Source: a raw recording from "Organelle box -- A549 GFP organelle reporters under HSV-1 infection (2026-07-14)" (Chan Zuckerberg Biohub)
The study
Live A549 human lung adenocarcinoma cells, each well carrying one GFP-tagged organelle marker, are left uninfected or infected with mCherry-tagged herpes simplex virus 1 (HSV-1) at MOI 3 and imaged on a spinning-disk confocal every 3 h.

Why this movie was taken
It is one of 32 infected fields (wells C4, D4) for this marker, alongside 18 uninfected control fields (A4, B4); it was not chosen for what it shows and may be uneventful. Four panels show one field: top left, GFP-tagged MAP1LC3B (autophagosome marker), maximum projection that may not span the whole cell depth; top right, label-free phase, one plane; bottom left, the virus's mCherry, which fills infected cells, one plane; bottom right, Hoechst (DNA), one plane. Seven frames at 0, 3, 6, 9, 12, 15 and 18 h after virus was added; 0.351 µm per pixel. Cells can move, divide or detach unseen between frames. Fluorescence is reduced in size, shown at gamma 0.7 with fixed contrast, and the brightest parts can saturate. No correction for bleaching, drift or focus.

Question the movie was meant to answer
Do the MAP1LC3B signal, cell shape, viral mCherry and Hoechst-stained nuclei change over 18 h after HSV-1 is added, and if so when and in which cells?

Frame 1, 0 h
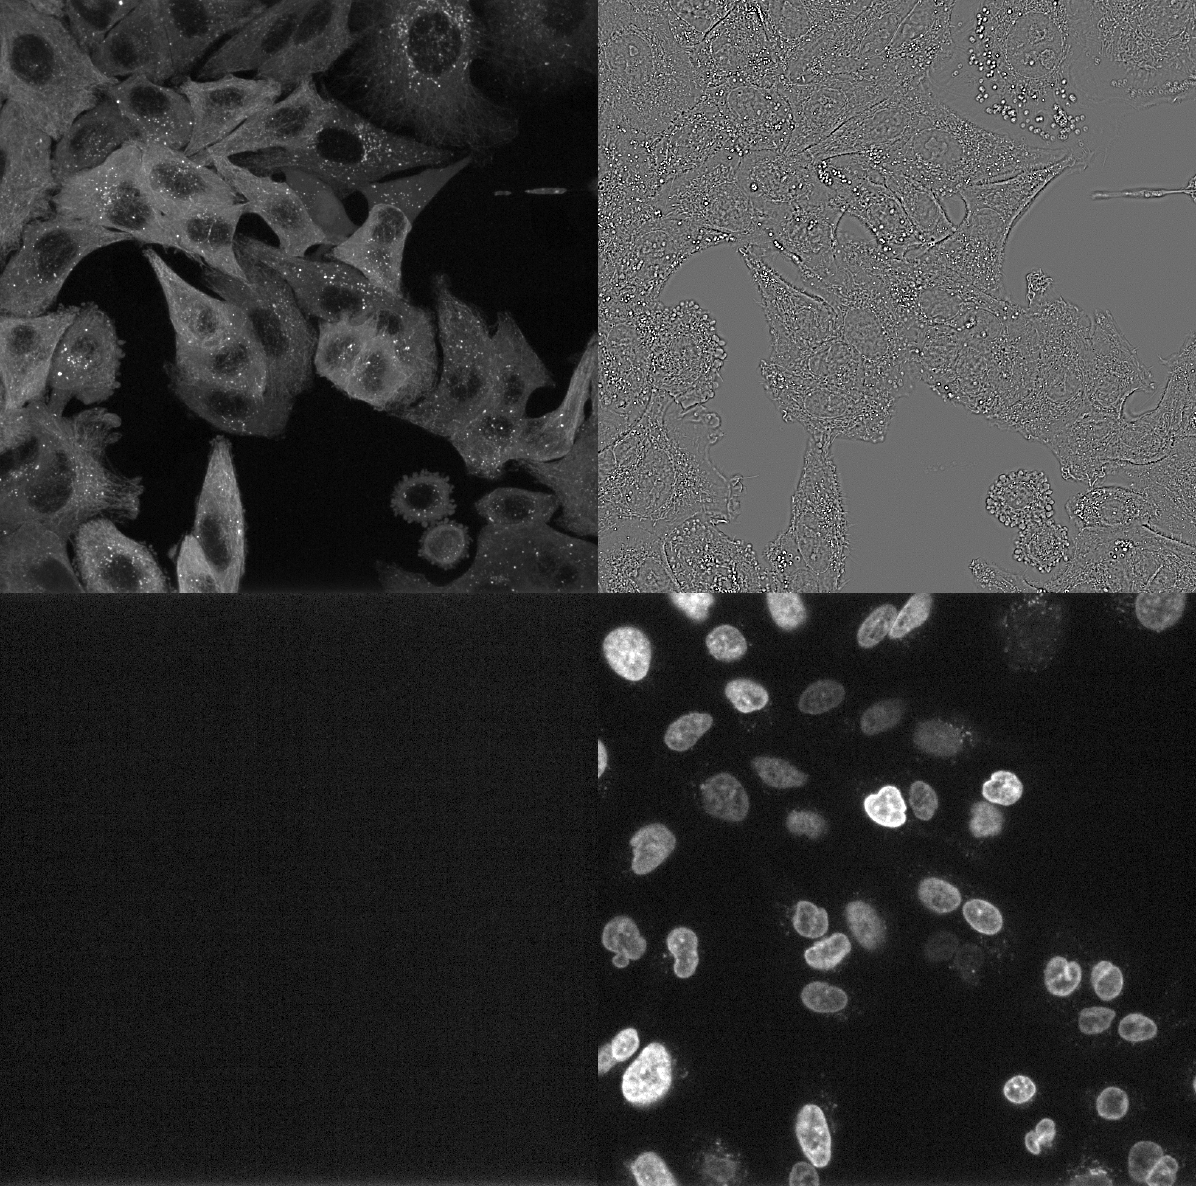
These A549 cells are a spread, partly confluent lung carcinoma culture that runs basal autophagy and so far shows no viral gene expression. MAP1LC3B exists as a soluble cytosolic form and a lipid-conjugated form on autophagosome membranes, so diffuse signal reports the soluble pool and puncta mostly mark autophagosomes, whose number depends on both formation and lysosomal clearance. Here most cells have a diffuse cytoplasmic haze around darker nuclei, plus scattered puncta. Expression differs between cells, and one large, flat cell has a dense ring of puncta around its nucleus and many phase-visible vesicles or droplets, perhaps a stressed or senescent cell.

HSV-1 fuses with the cell, sends its DNA into the nucleus, and there transcribes, replicates and packages it. In other cells its ICP34.5 protein binds Beclin 1 and restrains autophagy, so LC3 could shift either way. The mCherry panel is at background, as expected before the reporter has been made, so nobody can yet be called infected.

Hoechst shows mostly oval, textured nuclei, with some lobed or budded ones, typical of an aneuploid tumour line. Two small rounded cells with knobbly edges sit beside the sheet; they are probably poorly attached or dying, and since this is time zero, the virus is an unlikely cause.

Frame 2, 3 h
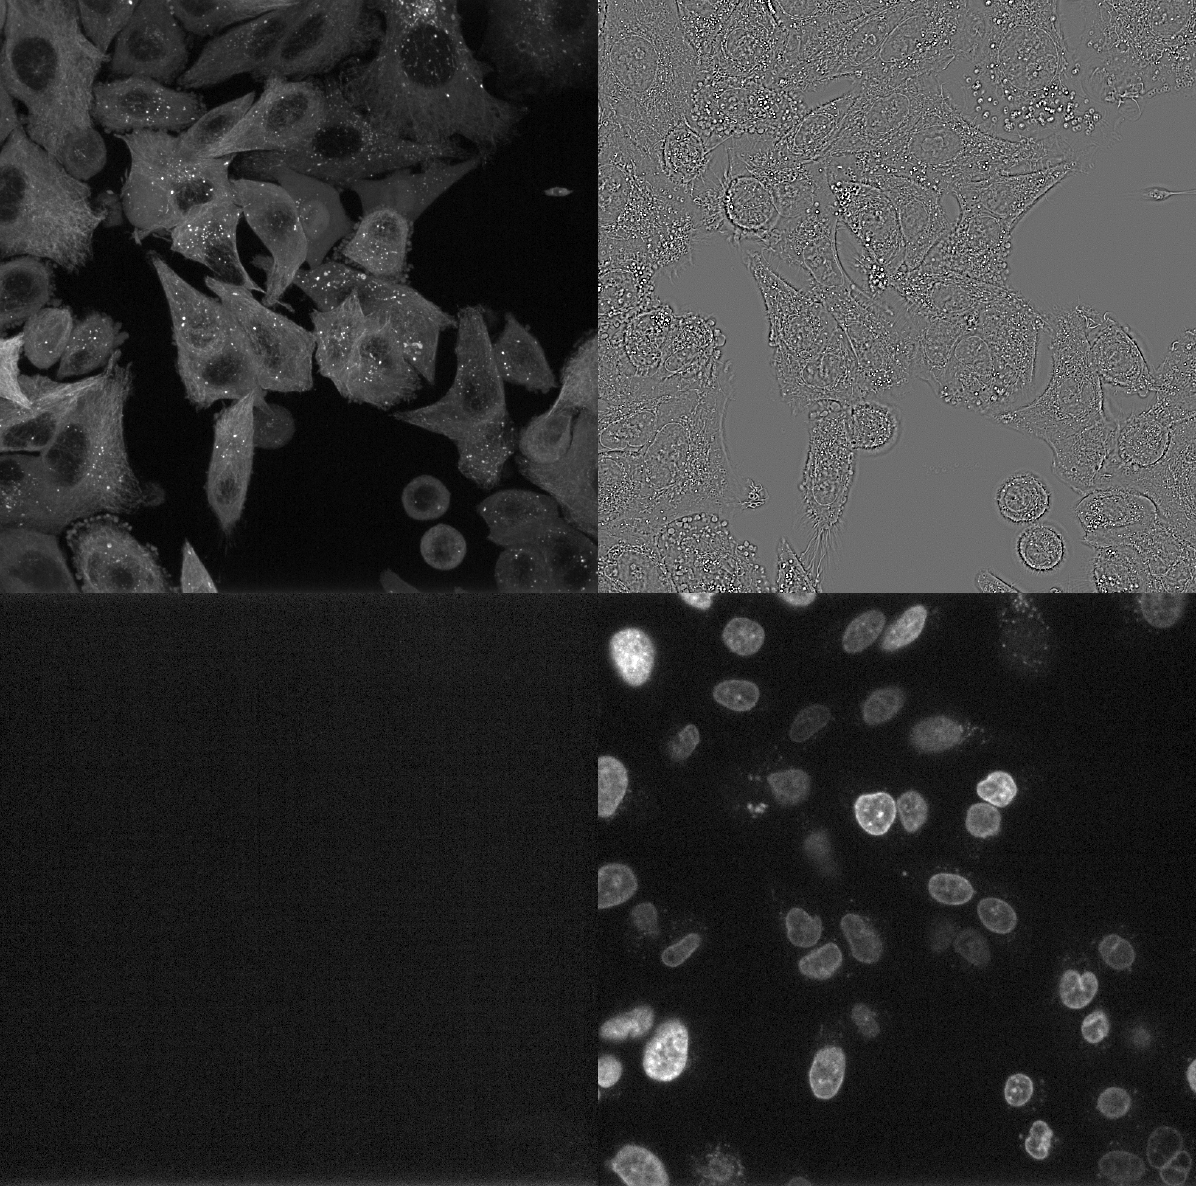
The cells are losing spread area and neighbour contact while viral reporter is only just emerging. Gaps open in the sheet, several cells are narrower or show retraction fibres, and new rounded cells appear. Covered area falls slightly (71 to 68%), whereas cells in two uninfected fields spread over this interval. That makes ordinary motility or shared handling unlikely and favours an effect of the virus. The rounded cells show no condensed chromosomes in the Hoechst plane, so mitotic rounding is unlikely too.

Two cells, the large flat one over its nucleus and a spread cell at the lower margin, carry mCherry barely above background, so they are probably already expressing viral genes. Every other cell is still at background, so retraction runs ahead of detectable reporter.

MAP1LC3B remains mostly diffuse, with coarser, brighter puncta in a few central cells. That could mean more autophagosomes or slower lysosomal clearance; most cells show no consistent shift.

Hoechst has dimmed by nearly half in the typical nucleus, but not in uninfected fields, while relative chromatin texture has hardly changed. Early chromatin loosening, altered dye uptake or a nuclear shift out of plane could each do this.

The two knobbly cells are now smooth spheres with intact nuclei, which weakens my earlier suggestion that they were dying.

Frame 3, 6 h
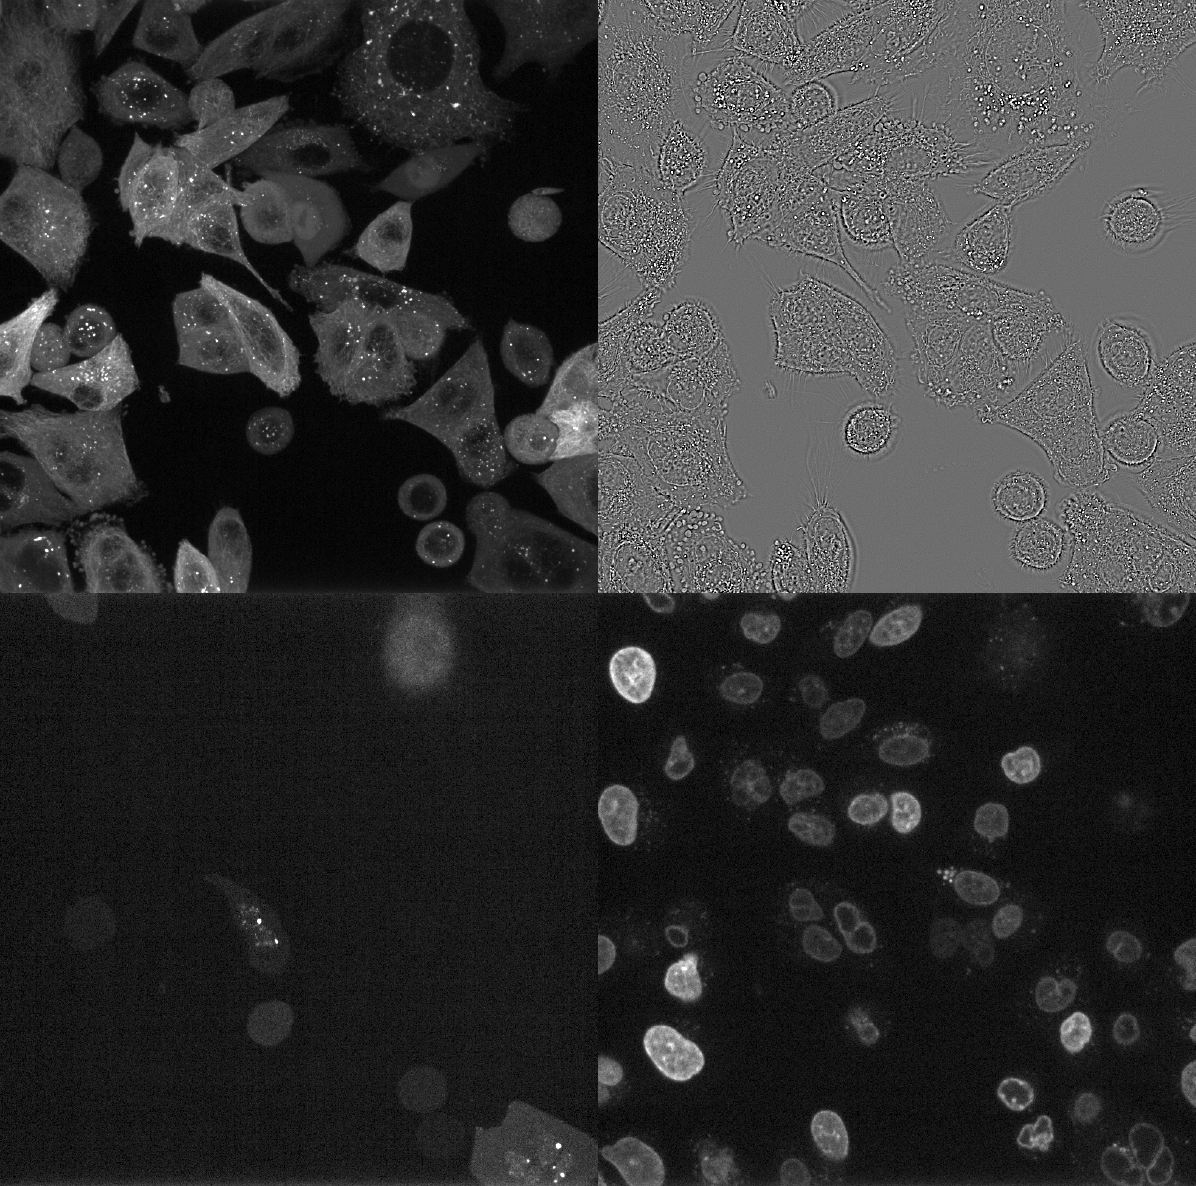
A minority of the cells are now making clearly detectable viral reporter, unevenly across the field. About eight cells show weak mCherry, including the two that were barely above background at 3 h: the large flat cell (mainly over its nucleus) and the spread cell at the lower margin. That spread cell and a teardrop-shaped one also hold mCherry puncta, and several rounded cells are positive. The two spheres present from the start are positive, but they rounded before infection could have caused it.

Other newly rounded cells have no detectable mCherry. Rounding therefore does not track the reporter yet; those cells may be at an earlier stage or stressed.

Several positive cells have nuclei with a sharp Hoechst rim and a hollow interior. In other work, growing HSV-1 replication compartments push host chromatin to the nuclear edge (PMC6832731); that is probably happening here, though some negative nuclei look similar.

MAP1LC3B puncta have become coarser and brighter across the field, most obviously in the flat cell and some rounded cells, with about half again as many bright puncta per cell area as at 3 h. Uninfected fields show no such rise. Shrinking cells crowd their puncta, so this is only partly a gain. It includes mCherry-negative cells, so it does not require detectable reporter. The mCherry puncta may be reporter trapped in lysosomes or aggregates.

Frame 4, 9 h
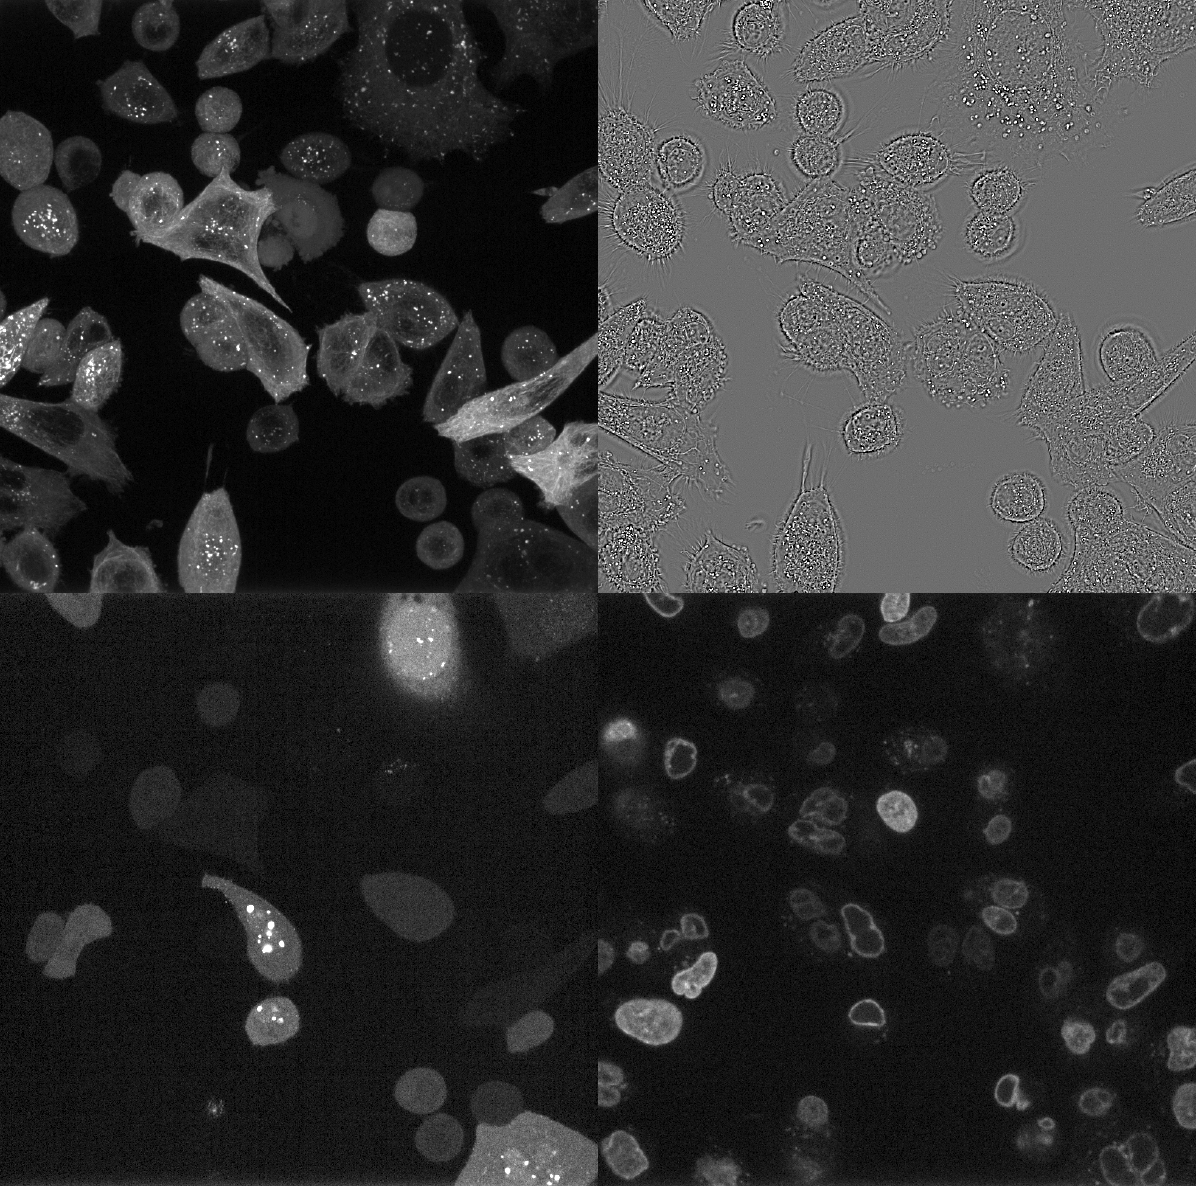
Viral gene expression is spreading through the culture and strengthening: about twenty-two cells now contain mCherry, some very faintly, against eight at 6 h, and the earliest positives are much brighter. The wide range of intensities suggests infection is starting at different times or moving at different rates, as expected at MOI 3.

The most strongly expressing cells now hold less punctate MAP1LC3B, with about half as many bright puncta per area as negative cells. Haze has also faded by about a fifth in the flat cell and in the rounded cell below the teardrop-shaped one. The two original spheres lost only their few bright puncta and kept their haze, while many weak or negative cells keep bright puncta. Uniform bleaching would not explain that difference. Viral shutoff of host mRNA, ICP34.5 or faster autophagic clearance could. The large mCherry puncta coincide with MAP1LC3B puncta no more often than chance; acidic lysosomes, which quench GFP, remain possible. In two cells, a spindle-shaped one and the upper cell of a rounded pair, mCherry puncta appear with little or no diffuse reporter.

More cells have retracted and rounded, including some without mCherry, so rounding still does not require detectable reporter. More nuclei have hollow, rim-like Hoechst, clearest in that rounded cell, whereas some negative cells keep filled, textured nuclei; this supports chromatin displacement by viral replication.

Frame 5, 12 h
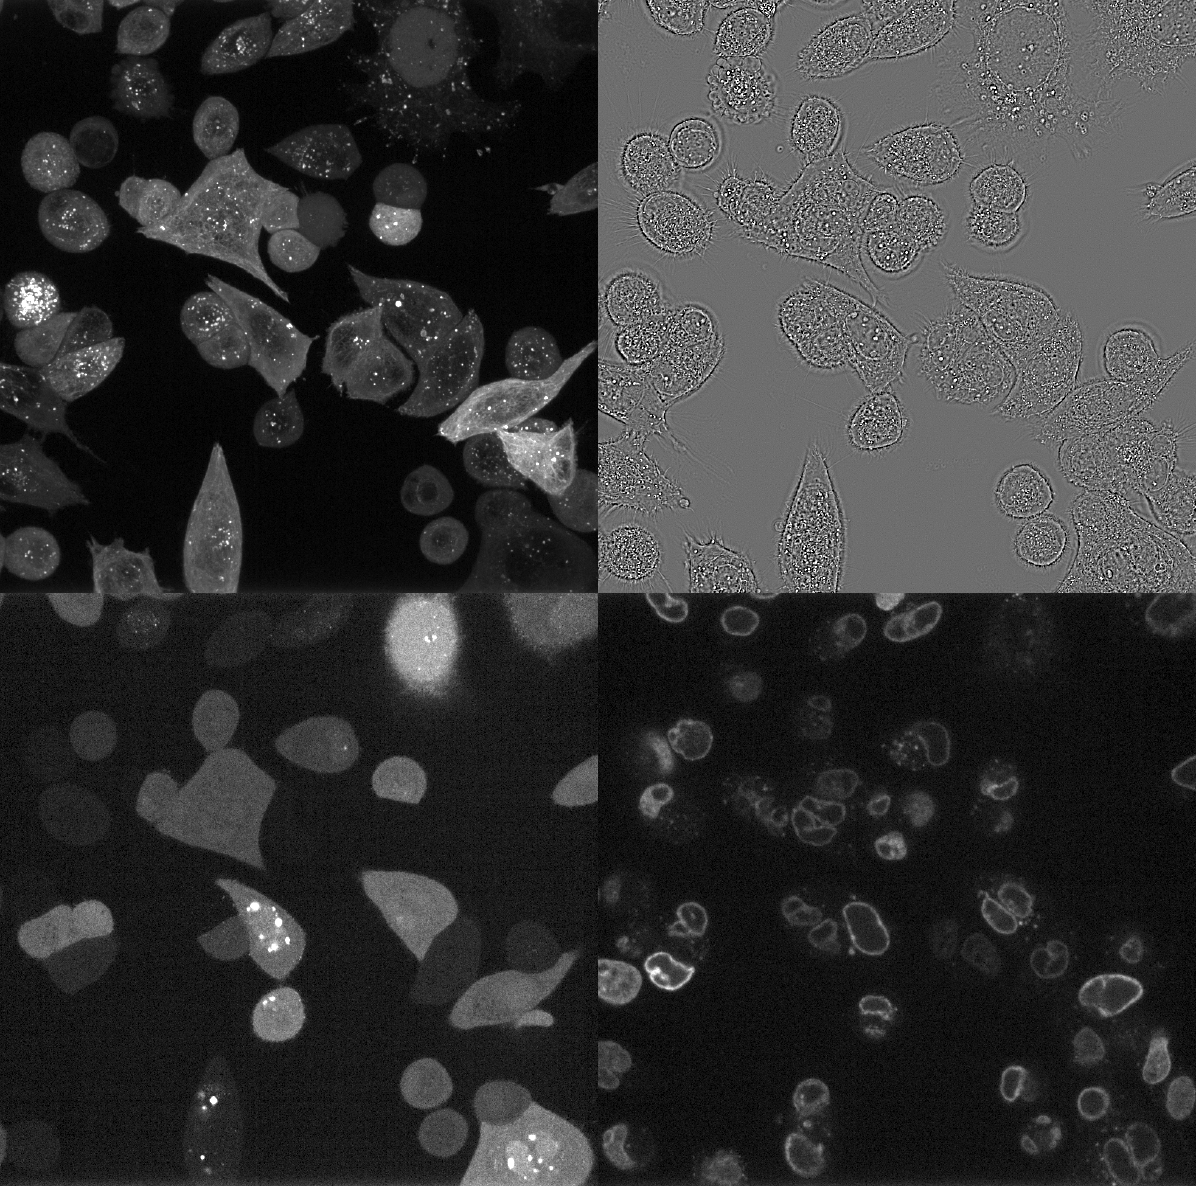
Viral gene expression has now reached most of the culture: about thirty cells contain mCherry, and the weakest cells at 9 h, including the star-shaped one, gained much of the new signal. Infection still doesn't dictate shape: that cell stays spread while positive, whereas some rounded cells lack detectable reporter.

The large flat cell, among the first positives, has changed most. Its ragged margin is retracting and its cytoplasmic MAP1LC3B haze has about halved, while its nucleus, dark at 9 h, is more than four times brighter and now outshines the cytoplasm. Thinning cytoplasm alone cannot brighten a nucleus, so soluble LC3 is probably accumulating there. EGFP-LC3 crosses the nuclear envelope only slowly in uninfected cells (PMC2843706), so binding or a leakier envelope may contribute. mCherry bleed-through is unlikely, since this nucleus was already mCherry-bright at 9 h.

The rounded cell below the teardrop-shaped one regained some puncta and haze, so its 9 h dimming was not a steady loss. One rounded cell at the left, with mCherry barely above background, is packed with MAP1LC3B puncta, perhaps partly concentrated by rounding. The spindle cell's mCherry puncta strengthened while its diffuse signal was still weak, so they need not follow high expression.

More nuclei are hollow with sharp Hoechst rims, consistent with spreading viral replication.

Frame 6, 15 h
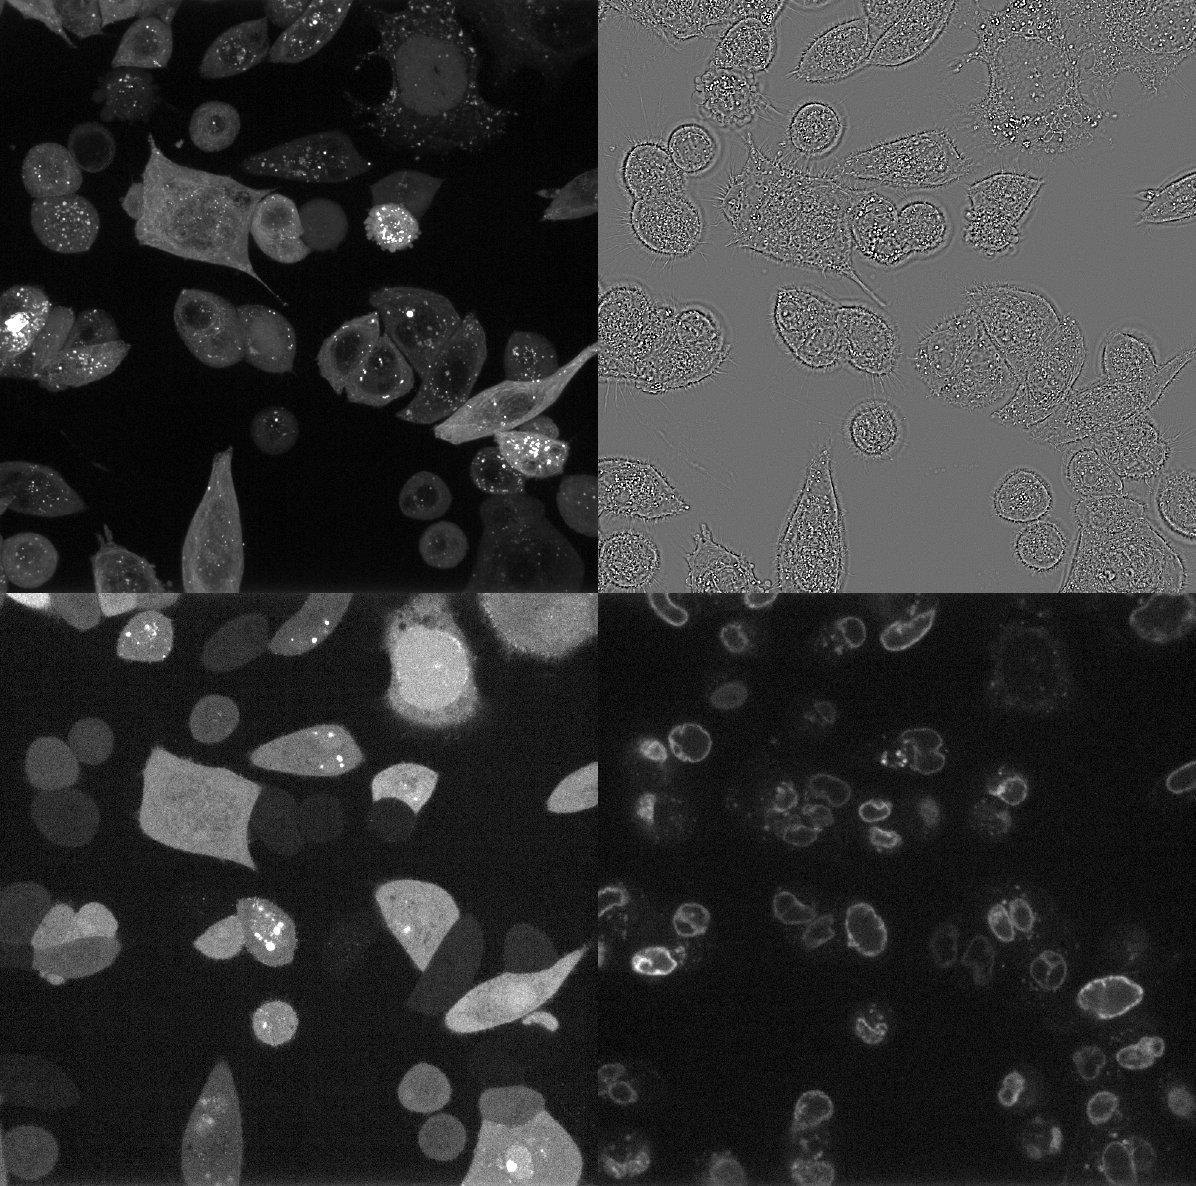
Viral expression now reaches all but about half a dozen cells, and MAP1LC3B responds differently from cell to cell. As mCherry doubled in the star-shaped cell, it lost most of its bright puncta but kept its haze. The teardrop-shaped cell with large mCherry puncta has rounded and lost its fibrous MAP1LC3B. Its nucleus brightened as its cytoplasm halved, so it now outshines the cytoplasm, the same reversal the flat cell showed at 12 h. Beside it, the upper of two rounded cells lost most of its puncta and a third of its haze while barely above background in mCherry, so puncta loss does not require strong reporter. The wedge-shaped cell instead nearly doubled its mCherry and kept its puncta.

Two cells with little or no mCherry went the other way. The lower cell of the upper-right pair and the angular cell below the bright elongated one had strong diffuse MAP1LC3B at 12 h; both are now packed with puncta, and the first has a knobbly surface. Redistribution from the soluble pool probably reflects LC3 lipidation, with stalled clearance possible; early infection or dying could trigger it.

The large flat cell keeps retracting, with mCherry-free vacuole-like holes in its cytoplasm. Some Hoechst rims are now crescents or fragments, probably advancing chromatin displacement, while the cells generally remain attached.

